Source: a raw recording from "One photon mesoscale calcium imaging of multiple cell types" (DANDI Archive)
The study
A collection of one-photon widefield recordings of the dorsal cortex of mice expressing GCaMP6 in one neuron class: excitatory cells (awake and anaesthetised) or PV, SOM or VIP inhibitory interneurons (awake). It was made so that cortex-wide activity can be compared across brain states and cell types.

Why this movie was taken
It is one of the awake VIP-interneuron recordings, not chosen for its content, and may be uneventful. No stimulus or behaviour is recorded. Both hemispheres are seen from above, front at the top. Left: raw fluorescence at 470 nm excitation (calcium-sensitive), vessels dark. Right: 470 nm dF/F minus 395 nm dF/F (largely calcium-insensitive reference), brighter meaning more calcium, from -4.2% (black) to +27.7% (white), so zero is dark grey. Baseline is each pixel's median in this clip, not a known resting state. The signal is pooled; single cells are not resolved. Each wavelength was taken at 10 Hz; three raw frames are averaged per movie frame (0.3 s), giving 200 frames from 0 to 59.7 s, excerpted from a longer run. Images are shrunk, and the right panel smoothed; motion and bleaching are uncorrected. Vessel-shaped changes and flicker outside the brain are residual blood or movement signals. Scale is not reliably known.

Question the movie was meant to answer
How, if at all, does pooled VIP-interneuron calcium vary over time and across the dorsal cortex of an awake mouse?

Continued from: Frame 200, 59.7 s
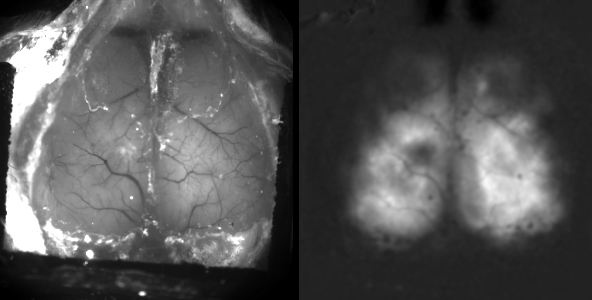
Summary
VIP interneurons receive long-range cortical, thalamic and cholinergic input. In other work they mainly inhibit SOM cells, which is thought to free pyramidal dendrites from inhibition (PMC7591255, PMC5030095). Here, VIP calcium is rarely uniform. Lateral and right central cortex start low (0.0 s), then regional activations lasting about one to several seconds alternate with broad lulls (around 9, 22-23 and 28.5-32 s). Activity often moves between frontal and posterior cortex (6.3, 10.5, 12.3, 45.6, 49.2 s), although both can be active together (14.1 and 39.9 s); before 49.5 s the two ends are uncorrelated overall. Mirrored sensorimotor bands appear near 16.5 and 33.6 s, and small patches remain at 36.0 s. The largest event becomes bilateral at 51.9 s in frontal and lateral cortex, as tissue outside the brain begins to move. Somatosensory areas lead at 52.8 s, posterior cortex joins by 53.7 s, and right posterior cortex is at the display ceiling from 56.4 to 59.4 s. At 59.7 s central and posterior cortex remain high while frontal cortex is only 2-4% above median. Shared drive on top of changing regional input probably explains this pattern, but neither was measured.

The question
The movie answers this partly. Pooled VIP calcium clearly varies over time and across areas: compare the patchy low at 0.0 s, the frontal activity beside lateral lows at 14.1 s, the weak mixture at 36.0 s, the bilateral somatosensory activity at 52.8 s and the strong posterior activation at 59.7 s. Many patterns are mirrored (left-right correlation about 0.6-0.9 before 49.5 s), but amplitudes often differ between sides. The changes are mainly in raw 470 nm fluorescence; the inferred 395 nm reference varies less and more smoothly. The movie does not prove what drives them. Tissue outside the brain shifts with the activations at 26.7, 48.6-49.2 and from 51.6 s, which suggests movement, but behaviour was not recorded. It also cannot show true resting levels, as zero is the clip median, or single-cell firing. Blood subtraction is incomplete, and vessel lines are visible even at 59.7 s. One animal and one minute cannot show how typical this is, although in one other VIP recording of this dataset (VIP09) the largest rise also began with strong movement outside the brain.

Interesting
1. The final event spreads in order, from frontal and lateral to posterior cortex, and leaves frontal cortex only weakly raised later (51.9-59.7 s). Its drive may reach areas with different delays or strengths, and it begins with movement. I am fairly sure of the order, but not of the cause. Repeated events with pupil, whisker and running records, plus acetylcholine sensor imaging, would test this.

2. Deep lows border active cortex (14.1 and 40.5 s). They are 2-4% drops in raw 470 nm fluorescence with almost no change in the inferred reference, so delayed blood inflow is an unlikely main cause. SOM cells could be suppressing VIP cells there, or excitatory drive could be lost. My confidence in inhibition is low. VIP and SOM imaging in the same mouse, with independent blood-volume measurement and GFP controls, could separate these.

3. Right posteromedial cortex swings unusually widely, with repeated bursts (11.1, 21.0, 45.0 s), from low at 36.0 and 52.8 s to the display ceiling near 57 s. At their peaks these bursts are as strong in raw 470 nm fluorescence as after subtraction, and the reference dips about 0.6 s later, as blood would. I am therefore fairly sure that firing contributes; lopsided recruitment and uneven expression remain open. Two-photon imaging of VIP cells at mirrored sites, across more runs and mice, would test it.

